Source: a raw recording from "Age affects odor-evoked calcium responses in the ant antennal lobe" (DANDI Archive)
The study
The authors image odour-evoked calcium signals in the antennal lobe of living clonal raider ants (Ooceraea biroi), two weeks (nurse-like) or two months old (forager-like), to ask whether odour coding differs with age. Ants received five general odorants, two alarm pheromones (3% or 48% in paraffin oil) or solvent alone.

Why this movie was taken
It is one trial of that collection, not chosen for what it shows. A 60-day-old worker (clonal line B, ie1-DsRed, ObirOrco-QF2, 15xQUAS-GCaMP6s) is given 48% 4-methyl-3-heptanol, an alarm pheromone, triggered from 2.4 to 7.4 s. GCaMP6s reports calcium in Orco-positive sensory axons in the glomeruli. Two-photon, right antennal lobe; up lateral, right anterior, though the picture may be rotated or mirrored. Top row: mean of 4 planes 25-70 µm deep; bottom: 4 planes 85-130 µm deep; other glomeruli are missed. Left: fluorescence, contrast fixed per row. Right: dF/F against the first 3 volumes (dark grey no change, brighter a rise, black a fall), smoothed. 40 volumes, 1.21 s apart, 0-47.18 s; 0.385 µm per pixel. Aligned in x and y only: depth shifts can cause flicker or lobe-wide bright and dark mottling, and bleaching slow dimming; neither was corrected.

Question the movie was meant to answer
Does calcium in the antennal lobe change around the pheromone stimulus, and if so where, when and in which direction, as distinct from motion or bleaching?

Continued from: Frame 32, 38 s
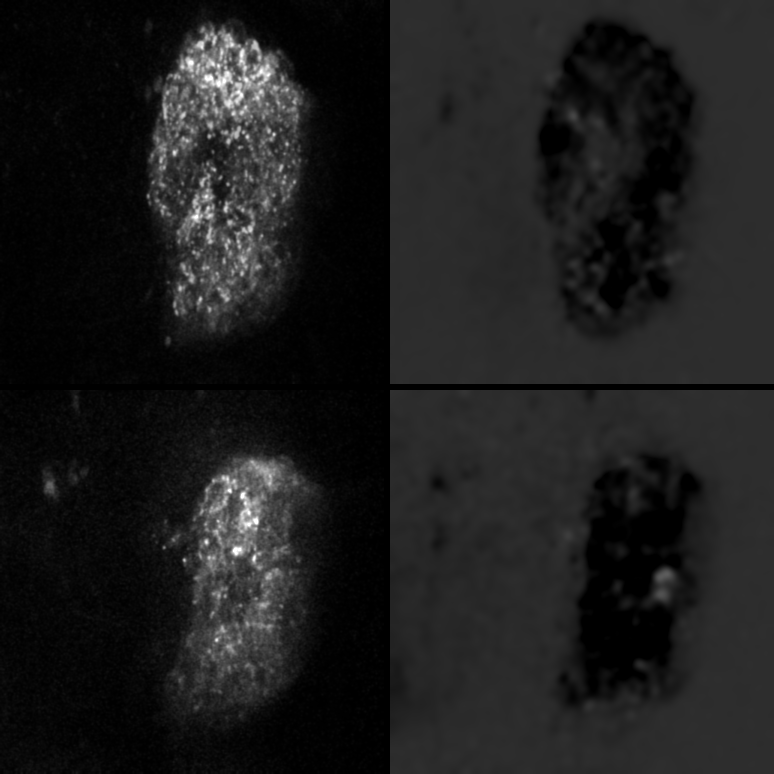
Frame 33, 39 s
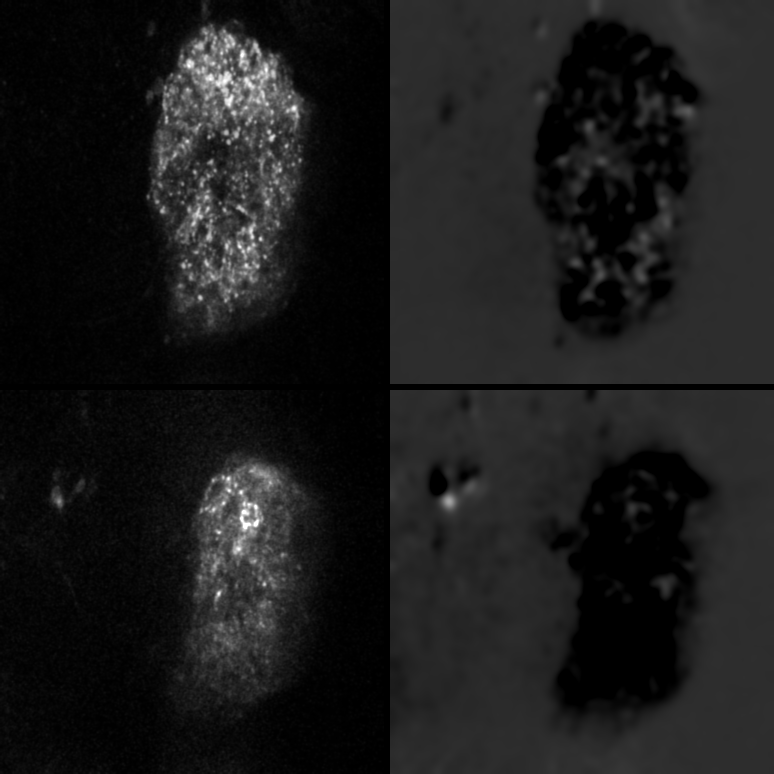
Another abrupt tissue displacement interrupts the slow decline, so the loss of GCaMP6s across the lobe within one volume is mechanical rather than a sudden silencing of sensory axons. Labelled specks outside the deep lobe show paired loss and gain as they shift medially and slightly anteriorly, and puncta beside its posterior margin disappear. The shallow outline barely moves while its terminals break into coarse mottling, so depth probably changed more than lateral position.

A small ring of bright terminals comes into view in the lateral deep lobe. It is probably the axon-rich rim of a glomerulus cut at a new level, since it barely rises above its darkened surroundings in dF/F; this is anatomy rather than a late pheromone response.

The responding deep glomerulus shrinks to a faint fragment at its usual anterior site. Its calcium may still be waning, but this drop is too abrupt, and too closely tied to the displacement, to be read as clearance. The deeper darkening likewise adds no evidence for inhibition.

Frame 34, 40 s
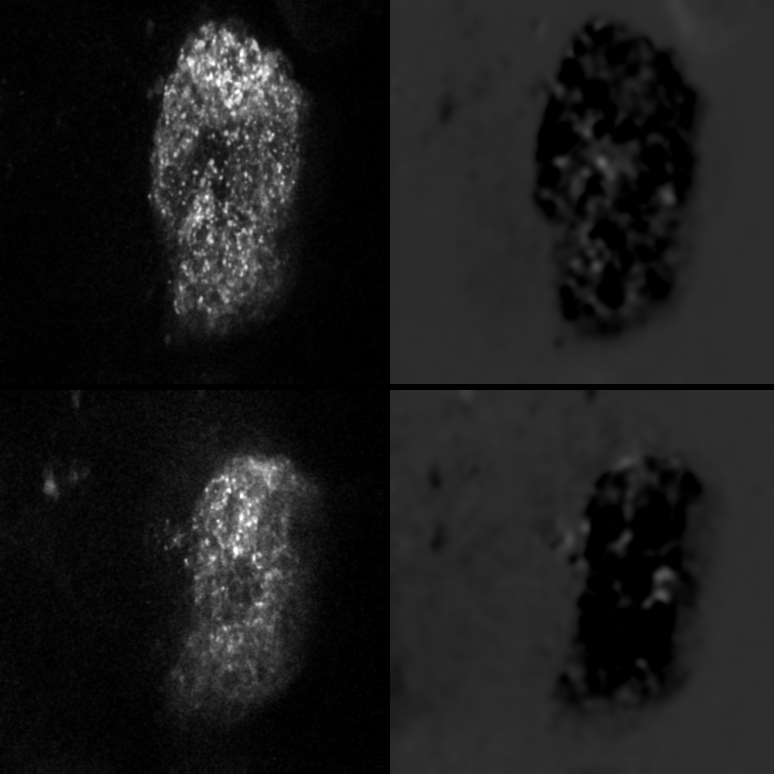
The antennal lobe partly springs back within one volume, and calcium signal from the responding deep glomerulus becomes easier to detect again. Its terminals regain a small, irregular GCaMP6s patch midway along the anterior margin, larger than the 39 s fragment but less compact than before the jolt. Much of that loss was therefore displacement. Some calcium probably remains raised more than 32 s after the trigger ended, though its strength cannot be judged while the planes are still offset.

The labelled specks outside the deep lobe lose their paired gain and loss, and puncta reappear beside its posterior margin, both showing the tissue moving back. The lateral deep ring vanishes as other granular terminals replace it, which supports reading it as anatomy passing through the planes.

Realignment is incomplete: the shallow lobe stays coarsely mottled around a clearer central gap. Most deep terminals remain below baseline, with slight lightening at the lateral and medial ends, so inhibition is still unproven.

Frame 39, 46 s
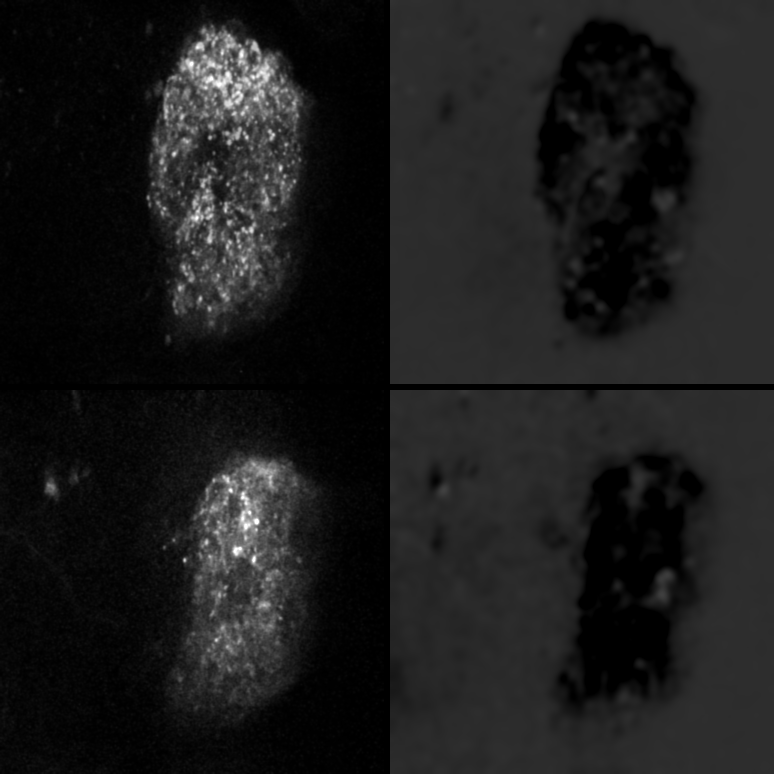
The responding deep glomerulus is losing most of its measurable calcium rise, although it still stands out about 39 s after the trigger ended. As the antennal lobe settles, its sensory terminals form a compact GCaMP6s patch midway along the anterior margin by 41-42 s, but the patch average falls from about 11% above baseline at 41 s to about baseline by 46 s. It stays roughly 20 percentage points above its darkened surroundings, so some calcium may remain raised if the same dimming is also lowering its signal. Slow pheromone clearance or receptor adaptation would give this decline, though repeated tissue shifts prevent a clean decay from being measured.

A small rounded patch now also persists at the shallow anterior margin, faint at 40 s and clearer from 42 s. It is only a few percent above baseline at most, but it contrasts with the dimming around it. It lies almost directly above the deep patch, so it is probably the top of the same glomerulus carried upward into the shallow planes rather than a late second responder, although a neighbouring glomerulus is possible.

That reading implies a lasting depth offset, which could also explain some of the persistent dimming. The shallow mottling eases by 42 s, but posterior and medial losses remain, as does the deep darkening; bleaching may add to both, and inhibition remains unproven.

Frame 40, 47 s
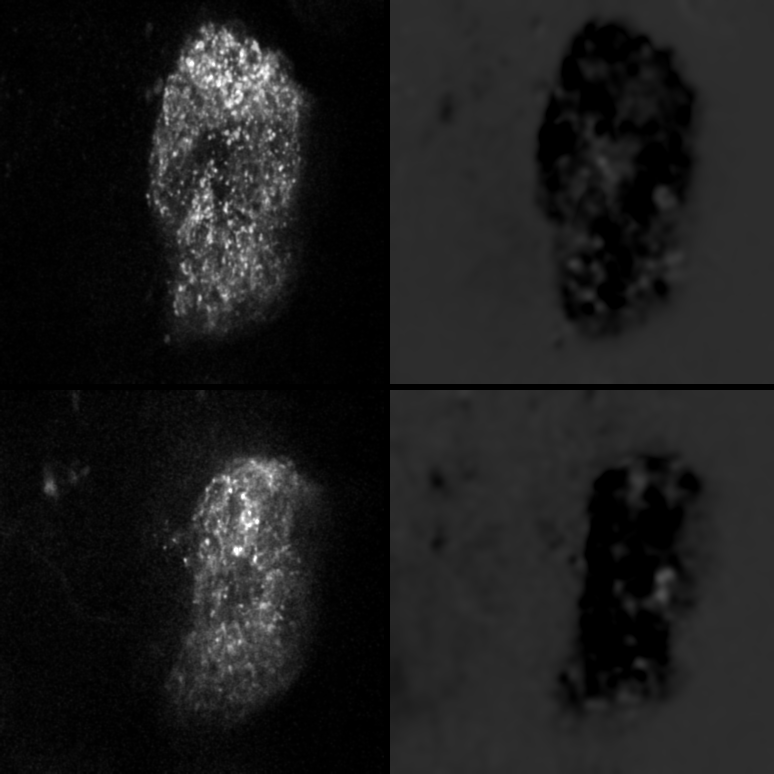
The responding deep glomerulus ends the trial close to its starting brightness: its GCaMP6s patch averages only about 4% above baseline, although its brightest part is near 18% and the tissue around it is about 18% below. Its sensory terminals may therefore still hold a little calcium almost 40 s after the trigger ended, or may have cleared it. The rounded shallow patch almost directly above is little changed, consistent with one glomerulus spanning both depths. Elsewhere only fine mottling rearranges, notably in the shallow middle and at the medial ends, while a labelled speck outside the deep lobe loses its small gain; that is slight tissue movement.

Across the trial, then, one glomerulus gives a secure rise, starting around the end of the stimulus, peaking about 12 s later at 19 s, and declining slowly toward baseline by 42-47 s. Lingering pheromone or prolonged receptor firing probably sustains it; in Drosophila, sensory axons in some glomeruli also stay active after an odour ends [PMC5960692]. The widespread dimming persists, but bleaching and a lasting depth offset could produce it, so inhibition is not shown. One trial cannot by itself prove the rise is pheromone-specific, or say anything about age.

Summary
Olfactory sensory neurons send axons from the antenna into antennal lobe glomeruli, where calcium entering their terminals drives transmitter release onto the next neurons. At 0 s the Orco-positive axons filled the lobe without a clear glomerulus-sized change. During the pheromone trigger (2.4-7.4 s), the first large change, at 4 s, was mainly tissue displacement. From about 7 s, one deep glomerulus midway along the anterior margin, about 8 by 13 µm, gained calcium. Its GCaMP6s rise filled from a faint ring to a compact patch by 15 s, peaked near 32% at 19 s, was still about 25% at 28 s, then declined to roughly baseline by 42-47 s, while staying some 20 percentage points above its dimmed surroundings. From about 40-42 s a rounded patch lay above it in the shallow planes, probably the same glomerulus. The lobe was displaced abruptly at 16, 21 and 39 s; each time the deep patch weakened or vanished, then returned in place as the tissue moved back. Most other deep terminals dimmed by about a quarter, in unequal steps and with little further loss after about 25 s.

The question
The movie answers largely yes for one place. Calcium very probably rises in one deep glomerulus midway along the anterior margin, beginning around the end of the trigger; the 17-19 and 25 s frames show it best. Its fixed place and return after displacement distinguish it from motion, and bleaching cannot brighten it. Two other trials of this ant agree: a second trial with the same pheromone lights a ring-shaped patch at the matching site from about 6-7 s, peaking near 18-19 s and back near baseline by 43 s, whereas solvent alone gives no sustained rise there. That makes a response to the pheromone likely, although one solvent trial and no other odour cannot show that it is specific to this compound. A smaller posterolateral shallow rise, from about 5-6 s to 19 s and faintly again at 25 s, is only a candidate. At 16 s, paired gains and losses at opposite edges mark movement. Widespread dimming is not demonstrated inhibition: this ant's solvent trial lost only about 5% of its deep signal, so ordinary bleaching may not explain it all, but its lower level after the 21 s jolt and later plateau fit a lasting depth offset. Late amplitude is unreliable, and unsampled glomeruli could have responded.

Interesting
1. The calcium rise peaks about 12 s after the trigger and takes some 20 s more to fade. A similarly slow course in this ant's second trial makes drift an unlikely sole cause. Lingering pheromone or prolonged receptor firing could keep an alarm signal active; in Drosophila, some sensory axons also respond after an odour ends [PMC5960692]. I am confident that it outlasts the trigger, but not of the cause. Measuring odour at the antenna with a photoionisation detector while recording receptor neurons, and comparing concentrations, would separate these.

2. The responding glomerulus begins as a faint ring and fills in, and it also looks ring-shaped in the second pheromone trial, while movement brings other labelled rings into view. Sensory terminals may concentrate in the glomerular rim, as reported in honeybees, with the centre recruited later. The rings are clear, but filling could be depth drift, so confidence in later recruitment is low. Fast volumetric imaging with a calcium-independent label, plus antibody staining of fixed brains, would test it.

3. Abrupt, largely reversible lobe displacements recur after the trigger, and those at 16 and 21 s move the shallow lobe by almost the same amount. They could be alarm-related muscle contractions or ordinary spontaneous movement. The solvent trial has none this large, but the second pheromone trial already has one at about 2.4 s, too early for a response to that odour pulse. Displacement is near certain; a link to pheromone is speculative. Filming the body and recording muscle activity during solvent and pheromone trials would test it.

